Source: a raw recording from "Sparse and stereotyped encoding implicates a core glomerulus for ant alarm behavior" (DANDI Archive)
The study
The authors image odour-evoked calcium in the antennal lobe, the brain's first smell centre, of living clonal raider ants (Ooceraea biroi). They ask how alarm pheromones are represented across glomeruli and how alike this is between individuals. General odorants and a paraffin oil control were also given.

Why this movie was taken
It is one of many recordings, each one odour in one ant; nobody chose it for what it shows, so it may be uneventful. A 60-day-old transgenic worker expresses GCaMP6s in olfactory sensory neurons (ObirOrco-QF2, 15xQUAS-GCaMP6s; also ie1-DsRed), brighter when calcium rises. 48% ethanol was given from 2.3 to 7.3 s. Two-photon, right lobe; up is lateral, right anterior, though the picture may be rotated or mirrored. 40 volumes, about 1.2 s apart, 0 to 47.18 s; 0.385 µm per pixel. Left: fluorescence, maximum projection of 8 of 33 planes (35-140 µm deep, 15 µm apart), dim planes brightened. Right: largest dF/F among those planes against the first two volumes, black 0% or less, white +180%; falls are not shown. Depth is lost in both panels. Sideways shifts were corrected per plane; depth drift and bleaching were not. Movement or drift can cause speckle, patches or bright edges at right.

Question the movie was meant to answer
Does fluorescence in the antennal lobe change around the ethanol pulse, and if so where, when and for how long?

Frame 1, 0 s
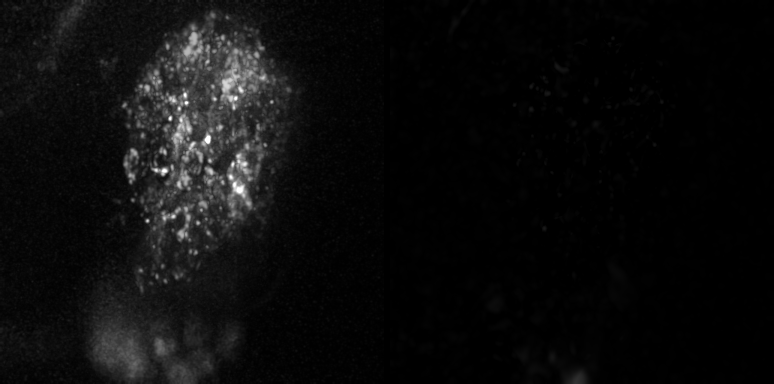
The antennal lobe is at rest, about two seconds before ethanol reaches the antenna. The labelled structures here are the axon endings of olfactory sensory neurons, whose cell bodies sit out in the antenna. In insects generally, neurons expressing the same odorant receptor send their axons to a shared glomerulus, where they synapse onto projection neurons and local interneurons; clonal raider ants have roughly 500 glomeruli. When an odour opens the receptor-Orco channels, spikes travel to these endings, voltage-gated calcium channels open, and GCaMP6s brightens as transmitter is released. The signal therefore reports the lobe's sensory input, not its processed output.

Resting fluorescence already outlines the lobe as an oval packed with bright puncta, probably axonal varicosities or terminal clusters. A few small rings with darker centres fit glomeruli whose sensory endings crowd the rim, as in other Hymenoptera. Brightness here mixes reporter level with resting calcium, so brighter spots are not necessarily more active. Blurred, rounded bodies beyond one end of the lobe are of uncertain identity.

The dF/F map is almost black, as it must be because this volume helps define the baseline; its faint specks are probably noise or slight movement. The test is whether ethanol recruits particular glomeruli, many, or none.

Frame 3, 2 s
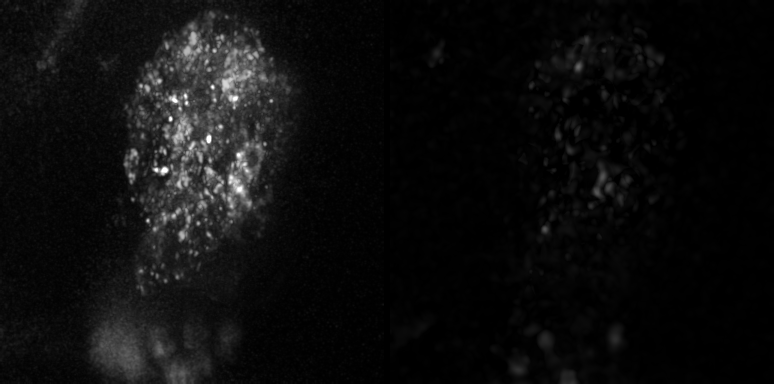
The lobe shows its first departure from rest just as the ethanol valve opens, but much of it looks like tissue movement rather than a clear odour response. Sensory endings at many sites show weak rises: a cluster near the bright glomeruli on one flank gains about 40%, and a compact spot toward the far end is at least as bright, with fainter patches around it. The resting anatomy changes too: a ring-like glomerulus near the centre becomes less distinct, while another on that flank gains a clearer rim. That is what a depth shift would do, bringing different endings into the sampled planes. The blurred bodies outside the lobe also brighten in the map, which favours displacement.

Early calcium entry at the flank cluster or the far-end spot remains possible, since this volume starts about 0.1 s after nominal onset and takes about a second to scan. Odour travel and spike conduction would leave little of it for a response. If receptor neurons are being driven, the same glomeruli should strengthen during the pulse and then decay.

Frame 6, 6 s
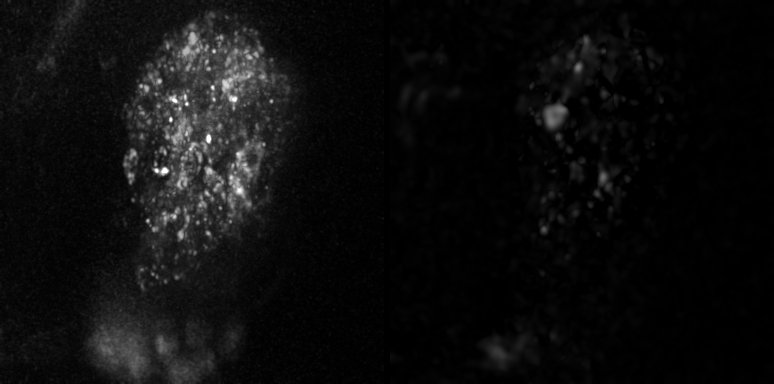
A single compact territory in the antennal lobe, about 8 to 9 µm across and so about the size of one glomerulus, now appears to be taking in calcium, making this the first convincing candidate for an ethanol response. It lies inside the lobe, toward the flank opposite the bright glomeruli. It was silent at 4 s, appeared at 5 s and roughly doubled to about 60% above baseline by 6 s, with ethanol still on. A filled, sharply bounded patch brightening in place is what is expected if receptor neurons sharing one receptor fire together into their common glomerulus. The lag of one to two and a half seconds after the valve opened probably combines odour travel with the slow rise of GCaMP6s. The patch barely stands out in raw fluorescence, probably because its resting signal is low.

The compact far-end spot is now about as bright, but it was already lit at 2 s when the tissue shifted and has changed little since. The cluster near the bright glomeruli did not keep building and is weaker by 6 s, and the blurred bodies outside the lobe fluctuated too, so movement still best explains them. Most of the lobe shows no comparable response, which suggests sparse recruitment. Decay after the pulse is the next test.

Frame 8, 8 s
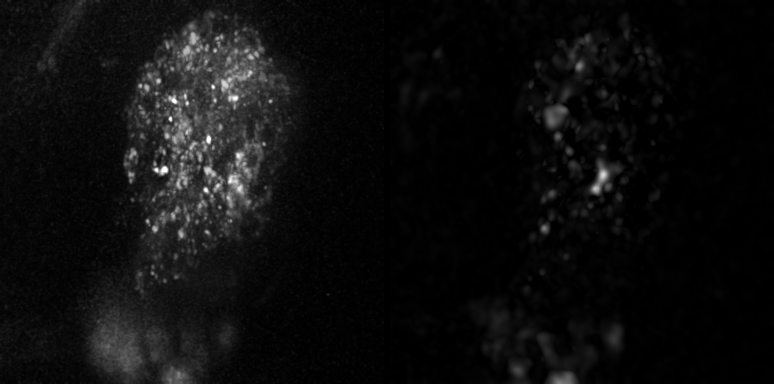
The candidate glomerulus is holding its calcium signal and only beginning to let it go: its patch keeps the same place and outline but dims modestly after 6 s. The 7 s volume starts almost exactly as the valve closes and the 8 s volume about 1.2 s later, so this fits receptor neurons losing their drive at ethanol offset. GCaMP6s releases calcium slowly, and residual odour may linger, so a gradual fall is expected.

The cluster beside the bright glomeruli does the opposite, strengthening at each step until it outshines the patch. A delayed or off-response is possible, but its irregular shape argues for displacement. So does the loss of the ring-like outline of the neighbouring glomerulus in the resting anatomy, and the blurred bodies outside the lobe brighten too. The tissue has probably shifted in depth again, as at 2 s. If so, this cluster should follow the movement rather than decay like the patch.

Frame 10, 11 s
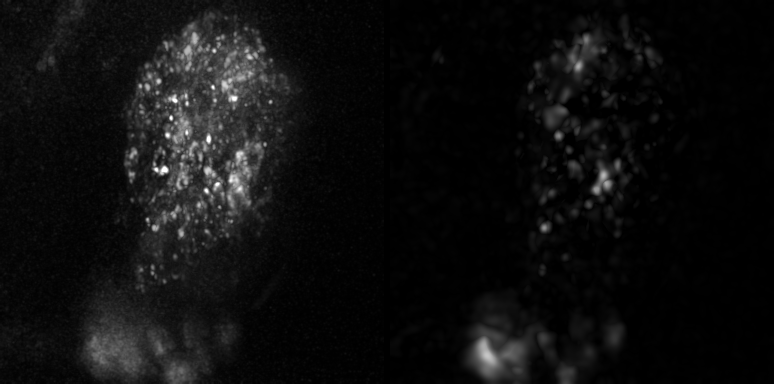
The candidate glomerulus keeps losing its calcium signal: its patch is dimmer at 10 s and again at 11 s, in the same place and with its outline still recognisable. Nearly four seconds after the valve closed it still holds more than half its 6 s rise. Mouse sensory neurons carrying GCaMP6s lose a single-spike signal with a time constant near 0.7 s [PMC5898788], so the indicator alone probably does not explain so slow a fall; residual odour or continued firing may stretch the tail.

Tissue displacement probably dominates elsewhere. The flank cluster strengthens to 10 s, then its core dims by 11 s while a neighbouring spot brightens, and the adjacent glomeruli regain clearer outlines in the resting fluorescence. Such reshuffling fits different endings entering the sampled planes, though a late response is not excluded. Outside the lobe, one blurred body brightens abruptly at 11 s with a sharp edge, as a moving boundary would.

A diffuse area toward the lobe's far end, already raised since the shift at 2 s, steps up again between 8 and 10 s. It moved first with the tissue and again after odour offset, so drift is more likely than ethanol-driven input, but persistence or decay will help decide.

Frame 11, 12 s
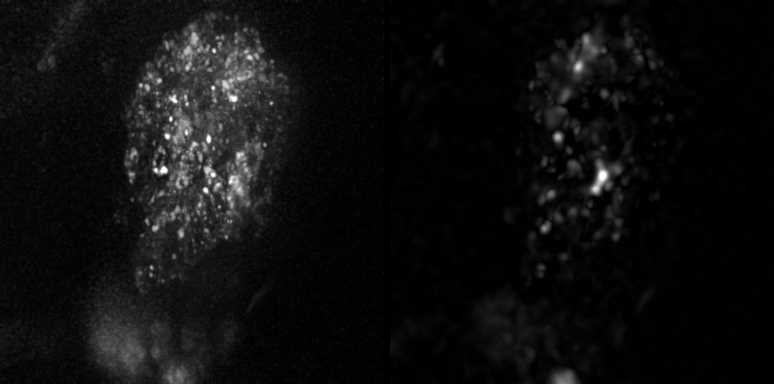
The lobe has been displaced again, and this movement, not new sensory input, probably drives most of the change in this second. Outside the lobe, the body that brightened sharply at 11 s falls nearly to baseline while another, farther from the lobe, brightens. Their resting outlines change too, and a thin strand beside them becomes clearer. Calcium in a fixed cell would not redraw anatomy this way, and so fast a loss would be unusual for GCaMP6s.

The flank cluster rebounds strongly, above its 10 s level, as the spot beside it dims. This exchange between neighbours, nearly five seconds after offset, fits endings shifting through the sampled planes, though delayed calcium entry remains possible. A compact spot beside the candidate glomerulus, nearer mid-lobe, also brightens in this one step, probably by the same movement.

The candidate glomerulus is fainter again but still in place, at about half its 6 s rise. Its smooth continued decline while its neighbours swing fits a waning ethanol response. The diffuse far-end area persists, showing no odour-locked recovery.

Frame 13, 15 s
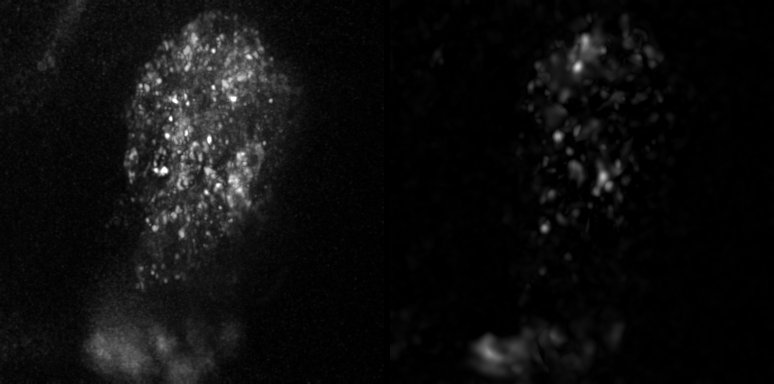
The candidate glomerulus is still recovering: its patch is fainter at each volume and by 15 s keeps about a third of its 6 s rise, nearly eight seconds after the valve closed. Receptor neurons that have lost their drive would produce this one-way decline as calcium leaves their endings, with lingering odour or firing probably slowing it beyond what GCaMP6s alone would. Its rise during the pulse and gradual fall remain the best evidence for ethanol-driven input, though from a single trial in moving tissue.

The flank cluster also fades at 13 s and more clearly by 15 s. This fall could be calcium leaving a late response, but the ring-like glomerulus beside it becomes distinct again in the resting fluorescence, so the lobe has probably moved back toward an earlier depth. The bodies outside the lobe support this: the one bright at 12 s dims, others brighten, and the thin strand disappears.

The diffuse far-end area persists without clear decay, which still favours drift over a response tied to the pulse.

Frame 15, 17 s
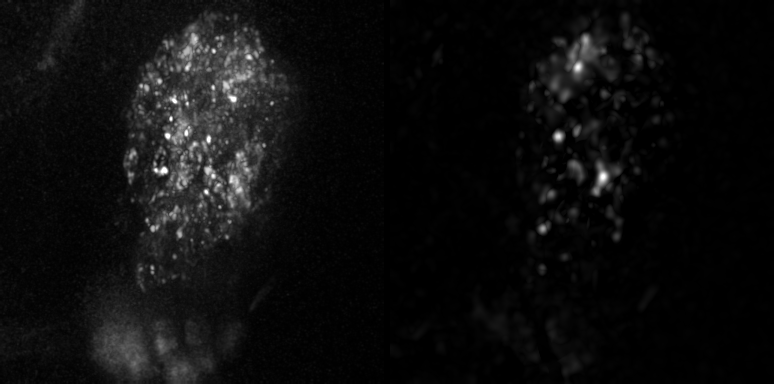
The candidate glomerulus has now lost nearly all its calcium signal: its filled patch can barely be told from its surroundings, almost ten seconds after the valve closed. The rest of the lobe has meanwhile returned to something like its 12 s arrangement. The thin strand outside it reappears, the flank cluster's core brightens as the spot beside it dims, and the blurred bodies fall almost to baseline. At 12 s the patch was still visible, so its absence now is better explained by calcium clearing from receptor-neuron endings than by displacement, although the match in depth is only approximate.

The flank cluster's repeated exchange with its neighbour, together with the returning strand, strengthens the case for movement over late calcium entry. The diffuse far-end area has strengthened and spread rather than recovered, and one small spot nearer mid-lobe also brightens. Both are probably accumulating drift, though spontaneous activity in receptor neurons cannot be excluded.

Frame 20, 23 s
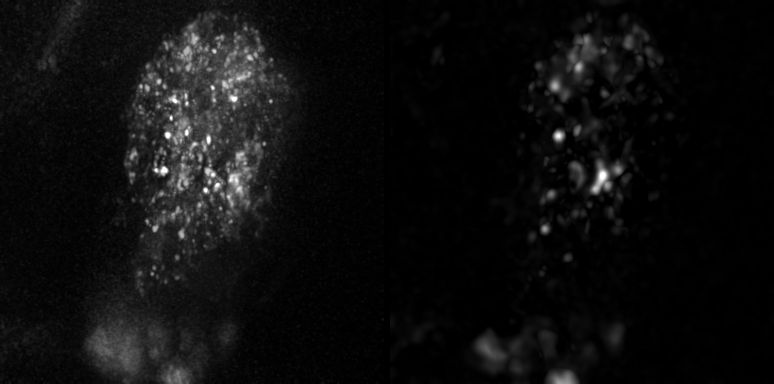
The antennal lobe shows no new ethanol-driven input: no glomerulus takes up the filled, in-place rise seen during the pulse, and the candidate glomerulus settles toward rest, almost sixteen seconds after the valve closed.

The clearest new change is a compact spot on the candidate's side, toward the far end, which climbs steadily from about 50% at 17 s to about 110% above baseline at 22 s. It begins roughly ten seconds after offset and brightens in resting fluorescence too, so a cluster of endings drifting into a sampled plane is likelier than odour input, though slow spontaneous calcium entry is not excluded.

The tissue keeps moving to and fro. The thin strand outside the lobe is lost at 18 s, clear again at 21 s and gone by 23 s, while the blurred bodies brighten at 18, 21 and 23 s with near-baseline volumes between, too abruptly for ordinary GCaMP6s decay. At 23 s the flank cluster brightens just as these bodies do and the ring-like glomerulus across the lobe blurs, so displacement probably drives it. However, at 15 s the cluster dimmed when the strand vanished, so the strand is a less reliable depth guide than I implied.

The small mid-lobe spot barely changes, favouring a lasting positional offset. The diffuse far-end area keeps its elevation but loses its brightest core at 23 s, again without odour-locked timing.

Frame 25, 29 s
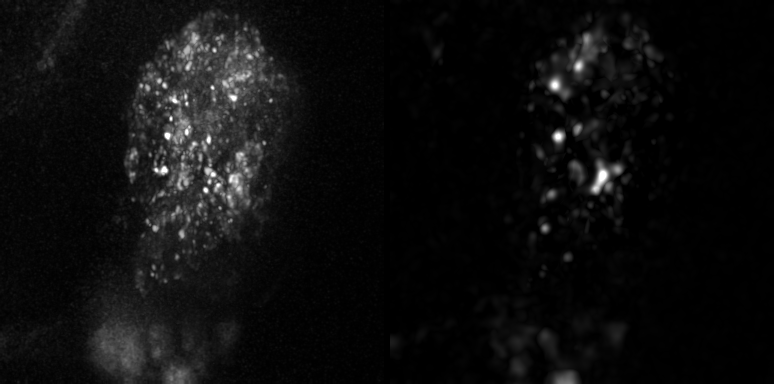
The antennal lobe still shows no renewed ethanol-locked input: no new glomerulus-sized patch fills in, and the candidate glomerulus stays near rest about 22 seconds after the valve closed.

The flank cluster dims at 24 s, then climbs steadily to a new high at 29 s. The bodies outside the lobe stay close to baseline for most of that climb and partly return only at 29 s, as the thin strand disappears. The cluster therefore does not simply follow the movement of those bodies, which weakens my explanation of its rise at 23 s. Slow depth drift within the lobe remains likely, but spontaneous calcium entry into these receptor-neuron endings is also possible.

The far-end area regains bright foci, with two compact spots strengthening, while the mid-lobe spot persists. Their late, lasting elevation fits endings drifting into the sampled planes better than a response to a brief pulse, though ongoing activity cannot be excluded.

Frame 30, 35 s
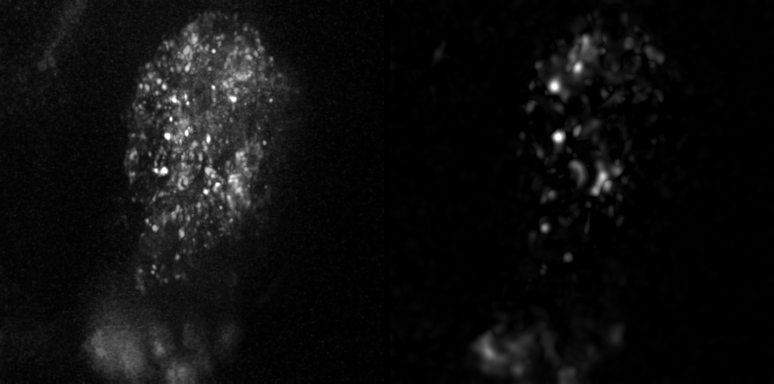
The lobe is probably rocking to and fro, with no renewed ethanol input: no new filled, glomerulus-sized patch appears, and the candidate glomerulus stays near rest almost 28 seconds after offset.

The flank cluster is high at 29, 31 and 34 s and lower at 30, 33 and 35 s, while a crescent beside it, possibly one glomerulus's rim of sensory endings, does the reverse. Calcium in two separate groups of receptor neurons could alternate, but such repeated opposite swings between successive volumes fit endings moving in and out of the sampled planes better. The 29 s high was therefore one phase of this alternation, which weakens the spontaneous calcium entry I raised then. A body rhythm such as hemolymph pumping or muscle activity could drive it, though volumes 1.2 s apart cannot reveal its true rate.

The bodies outside the lobe nearly fade by 33 s, then one edge brightens at 35 s, again like displacement. The mid-lobe and far-end spots hold steady, consistent with a lasting positional offset.

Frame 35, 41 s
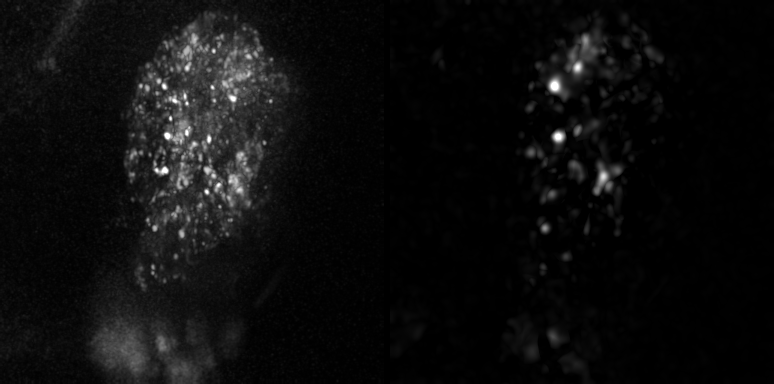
The antennal lobe is still being displaced, with no renewed ethanol input: about 34 s after offset, no filled, glomerulus-sized patch has returned. The flank cluster climbs to 39 s, then falls by 41 s. The bodies outside the lobe also peak at 39 s and nearly fade by 41 s, while the thin strand dims at 39 s and then clears, and a small ring of endings toward the opposite flank opens up. Anatomy changing alongside dF/F favours movement over calcium release and clearance, though the bodies are also dim at 36 s, when the cluster is already rising, so the two are only loosely coupled.

The crescent beside the cluster changes little, so the opposite swings I stressed at 35 s were not a lasting pattern. A small spot at the opposite lobe edge strengthens from 39 to 41 s, probably endings entering the sampled planes, although spontaneous firing is possible. The mid-lobe and far-end spots keep their offset.

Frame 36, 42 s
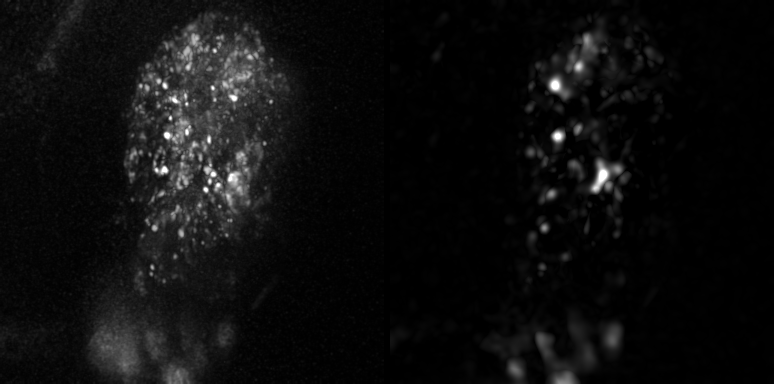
The antennal lobe has probably shifted again, with no sign of renewed ethanol input: the candidate glomerulus stays near rest almost 35 seconds after the valve closed. Between 41 and 42 s the flank cluster brightens sharply, just as several bodies outside the lobe rise from near baseline. Those bodies also change in the resting fluorescence, one losing its bright core while others become clearer, and the thin strand shortens and shifts. Calcium entry alone would not rearrange them.

The cluster keeps its elongated outline, and its bright spot strengthens in the resting fluorescence too, so a burst of receptor-neuron firing remains possible. Its joint rise with the bodies, as at 39 s, makes displacement likelier.

A short curved band also appears near the opposite edge, probably endings along a glomerulus's rim entering the sampled planes. The small spot at that edge stops strengthening, and the mid-lobe and far-end spots barely change, so the movement does not affect the lobe evenly.

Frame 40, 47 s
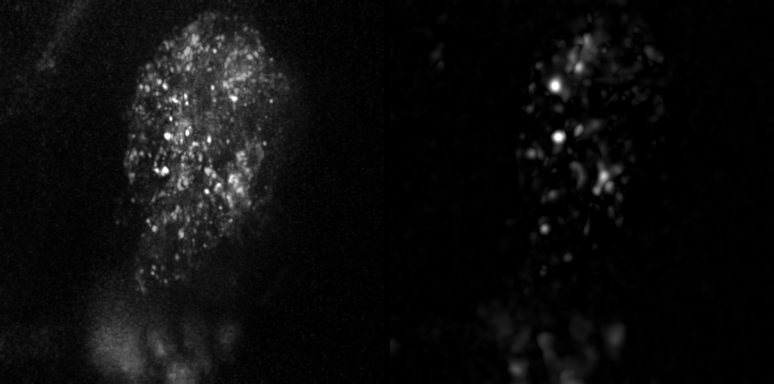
The antennal lobe ends the recording with no renewed ethanol input: the candidate glomerulus remains near rest almost 40 seconds after offset. The flank cluster drops most between 42 and 44 s, then wavers and ends dimmer at 47 s. The bodies outside the lobe mostly collapse in that same first step, and the thin strand fades and is gone by 46 s, so tissue displacement probably started the fall. The cluster's slower later decline could include calcium clearing from receptor-neuron endings, because the bodies partly return at 47 s while it dims.

The curved band near the opposite edge fades at once, as endings leaving the sampled planes would. The mid-lobe and far-end spots persist without odour-locked recovery, fitting lasting drift.

Overall, the best-supported response is sparse: one glomerulus-sized patch rises during the pulse, decays after it and is nearly gone by 17 s. A single trial cannot establish that ethanol caused it, and movement could hide weaker responses.

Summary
Olfactory sensory neurons carry odour signals from the antenna to glomeruli in the antennal lobe. GCaMP6s in their endings reports calcium entering as they fire, which is the lobe's input. At 0 s the endings form an oval of puncta with a few ring-like glomeruli. One glomerulus-sized territory, 8 to 9 µm across, was silent at 4 s, appeared at 5 s and peaked near 6 s at about 60% above baseline. It dimmed slightly by 8 s, just after ethanol ended, fell to half by 12 s and a third by 15 s, and was near rest by 17 s, without returning. This sequence fits receptor neurons being driven, then losing their drive. The fall, with a time constant of about 5 to 6 s, is slower than GCaMP6s in mouse sensory neurons after one spike, about 0.7 s [PMC5898788], so residual odour or continued firing probably prolongs it.

Most other changes probably reflect tissue displacement, beginning with the recording's largest single shift at 2 s. A flank cluster rose and fell repeatedly until 47 s, often as neighbouring anatomy or bodies outside the lobe changed. A diffuse far-end area rose with that shift, stepped up after offset and persisted, as did compact spots at mid-lobe and toward the far end, which fits lasting drift better than a pulse response.

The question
Partly. Fluorescence probably rises in one glomerulus-sized patch, on the flank opposite the bright glomeruli, the only part of the lobe that follows the pulse. The rise begins 1.3 to 2.5 s after nominal onset, peaks near 6 s and stays above its surroundings for about 12 s. The 4 to 8 s volumes show the rise and early decay; those from 10 to 17 s show the recovery. The 8 and 17 s frames above show the patch present, then nearly gone.

Companion recordings help but do not settle the cause. In the same ant, ethylpyrazine lights no such patch there, yet the tissue also shifts at 2 s, so that shift is not specific to ethanol. A second ethanol trial in this ant is overrun by movement. In one other ant, ethanol raises one compact patch, from 6 s to a peak near 8 s, which then fades; whether it is the same glomerulus is unclear. No paraffin oil recording was compared, so odour cannot be fully separated from valve effects, spontaneous firing or movement. Weak responses, unsampled depths or calcium falls could be missed.

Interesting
1. The candidate glomerulus fills almost evenly although it barely stands out at rest. Its receptor neurons may have low resting calcium or low reporter expression, their endings may spread through its core rather than crowd the rim, or brighter endings at other depths may mask it in the projection. Confidence: moderate for the pattern, low for the cause. Test: repeat ethanol with oil controls, then stain the endings in the same lobe.

2. A compact spot beside that glomerulus brightens in steps from about 10 to 16 s; another toward the far end climbs from about 12 to 28 s. Both then persist to 47 s, roughly tripling in resting fluorescence. In this ant's other recordings, a similar punctum at the far-end site is already present before ethanol, or doubles within one volume at 2 s with ethylpyrazine, so it is probably fixed anatomy drifting into view. Confidence: moderate for drift at the far-end spot, low at the other. Test: image finely spaced planes with a calcium-insensitive marker, with and without odour.

3. The flank cluster's core follows the outside bodies only loosely, while the small spot next to it follows them closely, so the tissue may deform unevenly, perhaps through hemolymph pumping or muscle activity. Confidence: moderate for movement, low for its source. Test: image one plane rapidly while recording heart and muscle activity.

